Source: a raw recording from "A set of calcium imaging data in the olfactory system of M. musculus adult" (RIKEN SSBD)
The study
In vivo two-photon GCaMP imaging of the adult mouse olfactory system (sensory neuron cell bodies, their axon terminals in glomeruli, and mitral/tufted cells), comparing activity during nasal airflow and during odors at several dilutions.

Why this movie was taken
It is one recording of an odor series, here enanthaldehyde, 1:100 (dilution inferred from the file name). The mouse is living and tracheotomized, with artificial sniffing, one cycle per 0.6 s (inferred). GCaMP3 (brighter when calcium rises) is in mitral/tufted cells of the olfactory bulb, inferred to be dendrites in glomeruli. Both panels show the same 509 x 509 µm field. Left: fluorescence in gray, lightly smoothed. Right: dF/F against the mean of 48-53 s, blurred; black no change, red to yellow to white increasing, blue to cyan decreasing. 88 frames, 0.429 s apart, 3-frame running mean, cover 39.9 to 77.3 s of an 81 s recording. Stimulus times are not recorded; odor onset at about 55 s is inferred from signal timing in sampled trials of the series, and the end is unknown. Motion and bleaching are uncorrected, so shifts can mimic dF/F changes. Single sniffs are not resolved; fast flicker or banding may be aliasing.

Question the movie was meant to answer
Does fluorescence in the field change around the time of odor delivery, and if so where, in which direction, and for how long?

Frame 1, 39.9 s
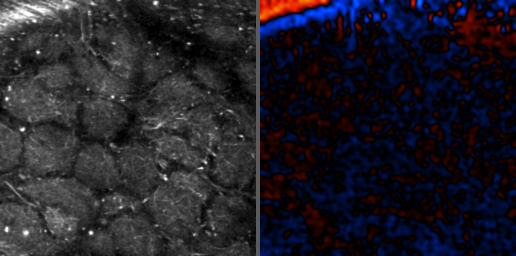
The mouse's olfactory bulb is at rest before the odor, with its glomeruli visible as rounded islands of mitral/tufted-cell dendrites, each filled with GCaMP3. Darker seams separate them, probably occupied by unlabelled juxtaglomerular cells, glia and vessels, and a few brighter fibres crossing the field are probably individual dendrites.

From other work, each glomerulus gathers axons from sensory neurons expressing one odorant receptor. Those axons release glutamate onto mitral/tufted tufts, depolarizing them and admitting calcium, while local interneurons restrain release and firing. Enanthaldehyde (heptanal), a seven-carbon aldehyde, should therefore recruit the glomeruli whose receptors bind it, and inhibition may lower calcium in others. At 1:100 the recruited set could be broad.

Artificial sniffing presumably already draws air over the epithelium, which can itself excite sensory neurons mechanically, so this is an airflow baseline rather than silence. Calcium now sits close to its later 48-53 s reference: the weak, mottled dF/F follows no glomerular outline, so no glomerulus stands out as active. The strong paired increase and decrease along the bright tissue edge most likely reflects a small shift of that boundary, not neuronal calcium.

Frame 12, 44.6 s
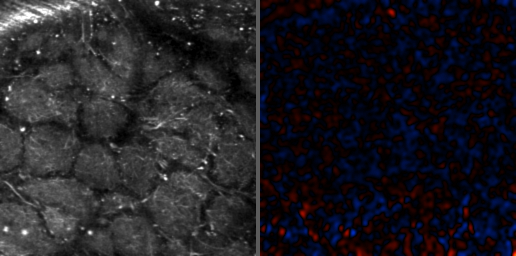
The mitral/tufted dendrites hold a nearly steady calcium level under airflow alone, but one small glomerulus at the lower margin is weakly active. Its signal fills its outline by 41.2 s, reaches about 14% above reference at 42.0 s and falls back to about 5% by 43.3 s, while the tissue there barely moves. This is probably a brief burst of spontaneous or airflow-driven input to its tufts; in other work endogenous and airflow-evoked sensory firing sustains resting glomerular activity [PMC13116878]. The others may not be silent either: mitral/tufted cells often fire in step with sniffing, but GCaMP3 reports sparse spikes poorly and the running mean spans about two sniffs.

The strong change at the bright tissue edge has faded by 41.6 s while the glomeruli beside it stay flat, which supports the earlier reading of a brief tissue shift. From 42.9 s, fine paired increases and decreases appear across the lower glomeruli, tracing fibres and borders rather than filling glomeruli, and this band then moves lower in the field. It probably reflects the bulb moving with breathing or pulse during the line-by-line scan, not a calcium wave.

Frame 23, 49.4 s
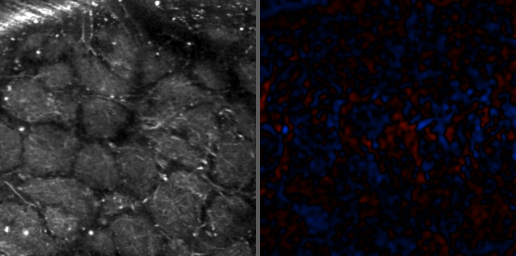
The mitral/tufted dendrites stay near their airflow baseline, with at most a faint, local calcium rise and nothing resembling a recruited set of glomeruli. The clearest candidate is a small, brighter glomerulus in the lower left: a weak increase builds there from 45.5 s, covers it and a strip beside it at 46.3-46.8 s, and is gone by 47.6 s. Probably a brief burst of spontaneous or airflow-driven input to its tufts, though a slight focus shift could do the same.

The broader increase at 47.6 s is less convincing. It peaks in the dim gap beside the dark-rimmed glomerulus, where little resting fluorescence inflates dF/F, and paired decreases along nearby fibres point to displacement. The tissue edge also shifts again from 45.5 to 46.8 s, so the bulb's motion recurs. This mouse breathes through its trachea, so breathing could move the bulb independently of the artificial sniffs. From 48 s the frames belong to the reference itself, so their flatness is partly built in.

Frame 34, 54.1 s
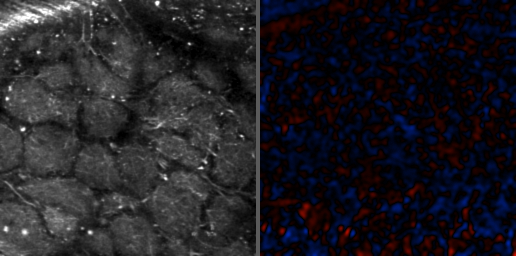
The mitral/tufted dendrites remain at their airflow baseline, with no recruited set of glomeruli up to 54.1 s, just before the inferred odor onset. The one unit that keeps changing is the small, brighter lower-left glomerulus. Its calcium signal sits up to 8% below reference at 49.4-50.2 s, rises about as far above it by 51.9 s, and fades by 53.2 s.

This recurrence makes spontaneous or airflow-driven input to that glomerulus more plausible. The tissue edge reverses sign in some of the same frames, so a small tilt or focus shift could contribute, but in a second trial of this odor the same glomerulus fluctuates without following the edge. Its larger neighbour above dips by only about 3% and does not recover as the small one fades, so it gives no evidence of local inhibition between them. The renewed increase at 54.1 s is harder to judge, because paired motion signals cross the lower glomeruli. The faint, diffuse decrease over the lower right from 53.2 s ignores glomerular borders, so it probably reflects displacement rather than odor-driven inhibition.

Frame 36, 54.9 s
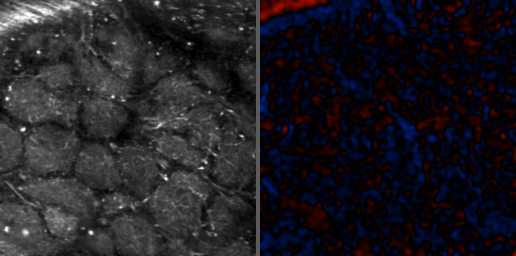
The mitral/tufted dendrites still sit at their airflow baseline at 54.9 s, so no odor-recruited set of glomeruli has appeared by the inferred onset. That fits odor not yet having arrived, or its first sniff being too recent: transduction, synaptic drive and GCaMP3's rise take a few hundred milliseconds, and the running mean blurs them further.

The small lower-left glomerulus is weakly raised again, by about 5-6% from 54.1 to 54.9 s. The rise is present at 54.1 s, before the tissue edge shifts at 54.5 s, and it does not grow when the edge moves. This modestly favours fluctuating input to its tufts, though a focus change remains possible.

A faint decrease lengthens beside the dark-rimmed glomerulus, following the dim seam and neighbouring fibres rather than filling a glomerulus. It is probably displacement of low-fluorescence tissue, not inhibition of mitral/tufted cells.

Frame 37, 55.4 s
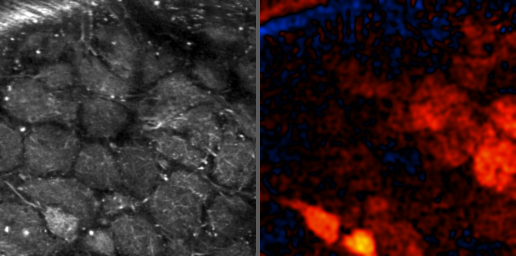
The mitral/tufted dendrites have begun a strong, selective calcium response, almost certainly to enanthaldehyde. Between 54.9 and 55.4 s, dF/F rises to fill whole glomeruli: most strongly the small one at the lower margin, which about doubles in fluorescence, then at similar levels of about 50-60% the small lower-left glomerulus and two along the right edge. A more diffuse increase spreads over the upper-right glomeruli. These units also brighten in raw fluorescence. The tissue edge shifts again, but displacement would not fill separate glomeruli to their outlines.

Probably sensory neurons carrying heptanal-sensitive receptors now release glutamate onto these tufts, and the depolarized dendrites admit calcium. Most left and central glomeruli stay near baseline, so even at 1:100 the drive is selective. The stronger units may have better-matched receptors, though the running mean and the line-by-line scan, which reaches lower glomeruli later in each frame, blur their order.

A tapering increase leads from the lower-left glomerulus along a fibre, perhaps a dendrite supplying its tuft. The weak decrease in the central glomeruli is too small to call inhibition.

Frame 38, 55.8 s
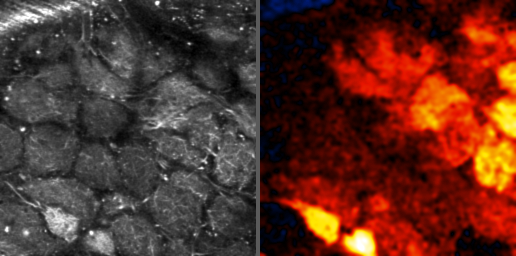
The mitral/tufted dendrites are deepening their calcium response and more glomeruli are joining it. The small lower-margin glomerulus remains strongest, more than tripling its resting fluorescence, while the small lower-left one, now about doubled, is matched or exceeded by three glomeruli along the right edge. The uppermost of these was near baseline at 55.4 s and is now almost as active as the one below it. The irregular group of upper-central glomeruli rises more weakly.

Continued odor inhalation probably keeps sensory-axon glutamate release high, while GCaMP3 integrates the calcium. Late joiners may have less sensitive receptors or receptor neurons reached later by the odor. Scan order could also contribute, since upper lines may be sampled earlier in each frame. In a second trial of this odor the two upper right-edge glomeruli rise together, so their lag here may be partly a sampling effect.

Most left and central glomeruli stay only slightly above baseline, perhaps from weak input or out-of-focus light, so the drive remains selective. The faint central decrease has vanished, giving no support for inhibition there.

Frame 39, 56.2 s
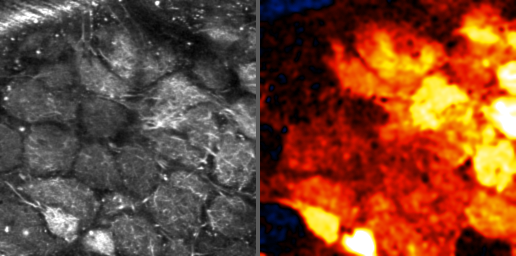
The mitral/tufted response is broadening as well as strengthening. Between 55.8 and 56.2 s, the right-edge glomeruli climb further, the large bright-fibred glomerulus beside them and the irregular upper-central group about double, and a lower-right glomerulus that was only weakly raised now fills strongly to its outline. The small lower-left glomerulus, among the first to respond, gains only about a fifth, so its calcium entry is probably nearing balance with clearance, or presynaptic inhibition and receptor-neuron adaptation are limiting its drive.

Weaker increases now cover most central and lower glomeruli, so the drive is less selective than it looked. At 1:100, lower-affinity receptors may be recruited, though scattered light could add to it. The dark-rimmed glomerulus rises by only about 14% despite strongly active neighbours, which argues against scatter alone.

The dim lower-left corner glomerulus falls to about 5% below reference. This is a candidate for inhibition by local interneurons, but it could equally be losing tonic sensory input, and displacement remains possible.

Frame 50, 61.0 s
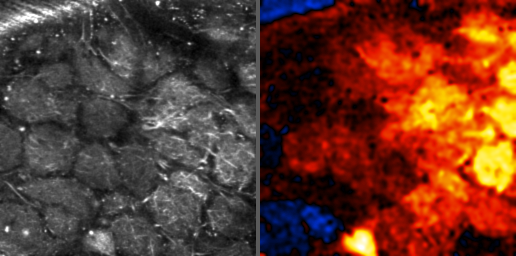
The mitral/tufted response peaks around 56.7 s, then splits by glomerulus into brief and sustained forms. The small lower-left glomerulus, among the first to respond, loses most of its calcium signal by 57.1 s, is near reference by 58.0 s, and lies 12-18% below it from 58.4 to 61.0 s; its larger neighbour also returns almost to reference. The adjacent lower-margin glomerulus stays strongly active, and the right-side units decline more slowly.

This contrast suggests that odor is still present while the small glomerulus has lost its drive. Its receptor neurons may have adapted or entered depolarization block, or periglomerular cells may be suppressing axonal glutamate release and the tufts. In other work, raising odor concentration turns steady glutamate input into rapidly adapting input in some glomeruli [PMC8059884]. The undershoot fits inhibition or loss of its earlier fluctuating baseline input. Motion cannot easily explain a whole-glomerulus collapse, also visible in raw fluorescence. The corner glomerulus stays about 10% below reference. Bulb inhibition could do this, since such suppression elsewhere disappears when glutamate receptors are blocked [PMC8578712]; but it is usually accompanied by reduced glutamate input [PMC8059884], so reduced sensory drive is as likely.

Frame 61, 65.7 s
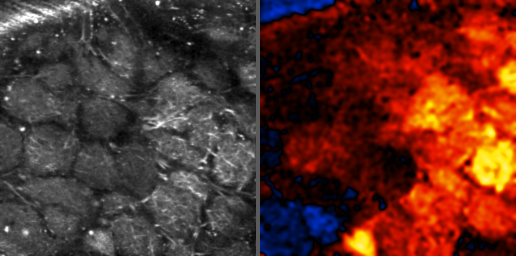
The mitral/tufted response is fading slowly and unevenly, with recruited glomeruli still active about ten seconds after the inferred onset. The irregular upper-central group loses about half of its calcium signal between 61.0 and 65.7 s, and so does the middle of the three right-edge glomeruli. The ones above and below it barely change, while the large bright-fibred glomerulus and the lower-margin one decline modestly. A decay this slow far outlasts GCaMP3's own decay, so synaptic drive probably continues, from odor still present or lingering in the mucus. Different decay rates could reflect receptor affinity, adaptation or presynaptic inhibition.

One central glomerulus, weakly raised at 61.0 s, falls to about reference by 62.7 s and stays there beside active neighbours. Loss of weak input or growing inhibition could explain this; its return to baseline alone cannot separate them.

The small lower-left and corner glomeruli remain below reference throughout, so their suppression is sustained. Bleaching is an unlikely cause, because unresponsive glomeruli at the left keep their resting level.

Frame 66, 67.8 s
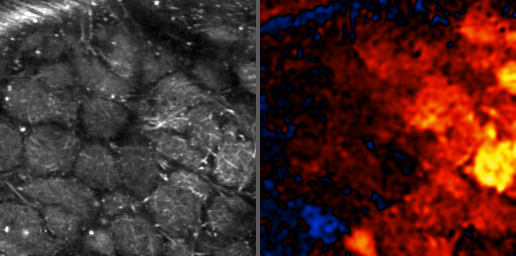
The mitral/tufted dendrites are losing their odor response faster, mostly at the end of this interval. Calcium in the lower-margin glomerulus starts down between 67.0 and 67.4 s and nearly halves by 67.8 s; the large bright-fibred one and several lower-right units fall with it between 67.4 and 67.8 s. A near-synchronous fall suggests a shared loss of sensory drive, probably odor ending or clearing from the mucus. A second trial of this odor falls at the same time in the same glomeruli, which makes a focus shift an unlikely cause.

The lower right-edge glomerulus and the uppermost one barely dim. Their receptors may be sensitive enough to respond to residual heptanal. Compression of the GCaMP3 signal is a weaker explanation, because the indicator has reported far larger increases in other glomeruli.

The corner glomerulus moves back from about 10% to 4% below reference from 67.0 s, as the lower-margin glomerulus begins to drop, while the small lower-left one stays below. Release from inhibition, or return of tonic sensory input as odor clears, would both fit; the tissue edge also shifts around 67.0 s, so displacement may contribute. The central glomerulus that had lost its weak response shows only patchy dips, too small to establish inhibition.

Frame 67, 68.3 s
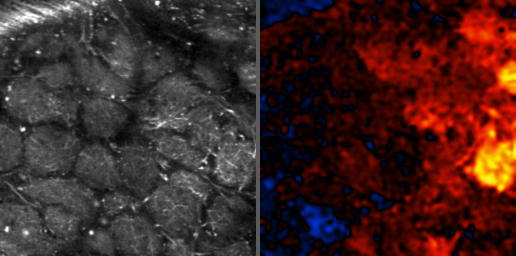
The mitral/tufted dendrites are rapidly losing odor drive in most recruited glomeruli, continuing the fall that began at 67.0-67.4 s. The lower-margin glomerulus drops from clearly active to only weakly raised within one frame. The large bright-fibred glomerulus and the lower-right units lose up to half their signal together, and raw fluorescence falls in the bright-fibred one. A fall this fast is near what GCaMP3's own decay and the running mean allow, so glutamate release there has probably dropped abruptly, as if odor delivery has ended. The tissue edge shifts again, but that would not easily dim so many separate glomeruli in the same direction.

The lower right-edge glomerulus stays strongly active but dims by about a sixth in this frame, so it shares some of the lost drive and its signal is not simply saturated. The uppermost right-edge glomerulus does not dim at all. Residual heptanal on sensitive receptors remains plausible for both. A thin process reaching the lower one stays raised as its surroundings fade, and is probably a dendrite of the same cells.

The small lower-left glomerulus stays below reference despite its neighbour's collapse, so its suppression does not simply follow that neighbour's activity.

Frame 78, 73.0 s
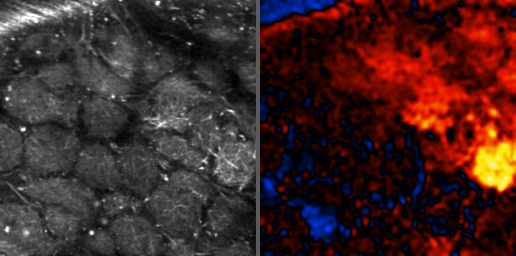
The mitral/tufted response is contracting to one strongly driven glomerulus, while several others settle at a weak, lasting level. The lower-right and lower-margin units are close to reference by 69.1 s. The uppermost of the three right-edge glomeruli falls later, losing about half its signal between 69.1 and 71.7 s; the middle one stays weakly raised. The lower one dips to about 110% above reference at 68.7 s, then climbs back to about 150% by 72.6 s. Residual heptanal on sensitive receptors could sustain it, although prolonged firing of its receptor neurons or recurrent excitation among its own mitral/tufted cells could too. Elsewhere, glutamate input to some glomeruli also returns only slowly after odor offset [PMC8059884].

The large bright-fibred glomerulus also recovers, from about 32% at 68.7 s to 54% at 73.0 s, and the upper-central group partly regains its signal. A second trial of this odor repeats all three recoveries, so they are probably a real partial rebound after the abrupt loss of drive, perhaps as inhibition relaxes. The decrease along the seam below the bright-fibred glomerulus, where the tissue has shifted, is more likely displacement.

The small lower-left glomerulus remains about 20% below reference although its active neighbour has quietened, so adaptation, lasting inhibition or lost baseline input remain possible.

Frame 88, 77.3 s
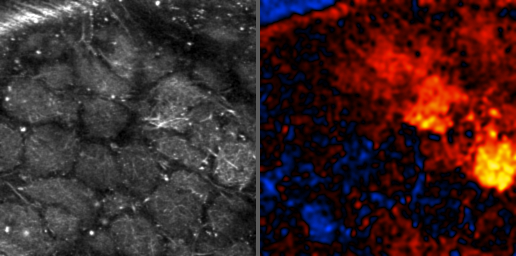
The mitral/tufted dendrites end the movie still partly activated, about 22 s after the inferred onset. The lower right-edge glomerulus declines by about a sixth from 73.9 s, to about 125% above reference, and stays clearly the most active, so its drive probably persists through residual heptanal on sensitive receptors or prolonged receptor-neuron firing. The middle right-edge glomerulus that touches it holds at about 40%, while the uppermost falls towards 25%, so adjacent glomeruli recover on separate schedules.

The large bright-fibred glomerulus stays raised throughout. At 76.4 s the tissue edge returns almost to its reference position without lowering that signal, which favours real calcium over a focus shift, although the decrease along the seam below remains.

A lower-right glomerulus, recruited earlier, dips up to 8% below reference at 74.3-75.6 s and largely recovers by 77.3 s, while a central one dips weakly from 74.3 s. Brief inhibition or reduced airflow-driven input could do this, but the dips are small and the field is displaced most at this time, so motion could contribute. The small lower-left glomerulus remains about 20% below reference to the end, so its suppression outlasts most of the excitation.

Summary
Each glomerulus pools axons from sensory neurons that share one odorant receptor. Their glutamate drives calcium into mitral/tufted dendrites, while local interneurons restrain them. From 39.9 to 54.9 s these dendrites stayed near their airflow baseline, apart from weak fluctuations in a small lower-left glomerulus, one brief rise in its lower-margin neighbour near 42 s, and motion signals.

Between 54.9 and 55.4 s, selected glomeruli filled with calcium signal, presumably driven by enanthaldehyde. By 56.2 s the response was broad but very unequal, and it peaked around 56.7 s. Glomeruli then diverged. The small lower-left one collapsed by 57.1 s and lay below reference from 58.4 s to the end. The upper-central group and the right side declined over many seconds. From 67.0 to 68.7 s, calcium fell sharply in the lower-margin, bright-fibred and lower-right glomeruli, probably because odor delivery ended. The bright-fibred, upper-central and lower right-edge glomeruli then partly recovered. At 77.3 s the lower right-edge glomerulus was still strongly active, so the circuit had not returned to baseline. A second trial of the same odor repeats these main steps in the same glomeruli.

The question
Yes, fluorescence changes, and the movie shows where and in which direction clearly. Flat glomeruli at 54.1-54.9 s become active at 55.4 s, and by 56.2 s increases fill most right, upper-central and lower-margin glomeruli. Decreases are fewer and weaker: the corner glomerulus by up to about 10% from 56.2 s until about 68 s, and the small lower-left one by about 20% from 58.4 s.

Duration is answered only partly. Excitation lasts a little over two seconds in the briefest unit and at least 22 s in the longest, beyond the movie's end. The repeated onset near 55 s and sharp fall near 67-68 s suggest roughly 12 s of stimulation. Odor times are not recorded, though, so exact latency, off-responses and attribution to odor rather than airflow remain unproven.

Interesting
1. The small lower-left glomerulus fluctuates before odor, responds among the first, then collapses into lasting suppression, and does so again in the second trial. Its receptor neurons may be very sensitive and enter adaptation or depolarization block, or inhibition may take over. In other work, higher odor concentrations make glutamate input to some glomeruli adapt rapidly [PMC8059884]. The reversal is convincing; its cause is uncertain. Imaging its axon terminals across dilutions, with and without GABA receptor blockers, would separate these.

2. The lower right-edge glomerulus dips when most others lose their drive, recovers within a few seconds, and stays strongly active while the two glomeruli above it settle far lower. Residual heptanal on sensitive receptors, prolonged receptor-neuron firing or recurrent mitral/tufted excitation could explain this. Persistence is clear, its origin is not. Measuring odor with a photoionization detector while imaging axon terminals and dendrites would show where it arises.

3. The corner glomerulus falls below reference as its neighbours activate, and returns as they lose their drive around 67-68 s, in both trials. The repetition makes motion an unlikely sole cause. Inhibition within the bulb could explain it, but so could reduced sensory input: elsewhere, suppressed mitral/tufted calcium nearly always comes with suppressed glutamate input [PMC8059884]. Imaging glutamate and calcium together there, and silencing periglomerular or short-axon cells, would separate these.

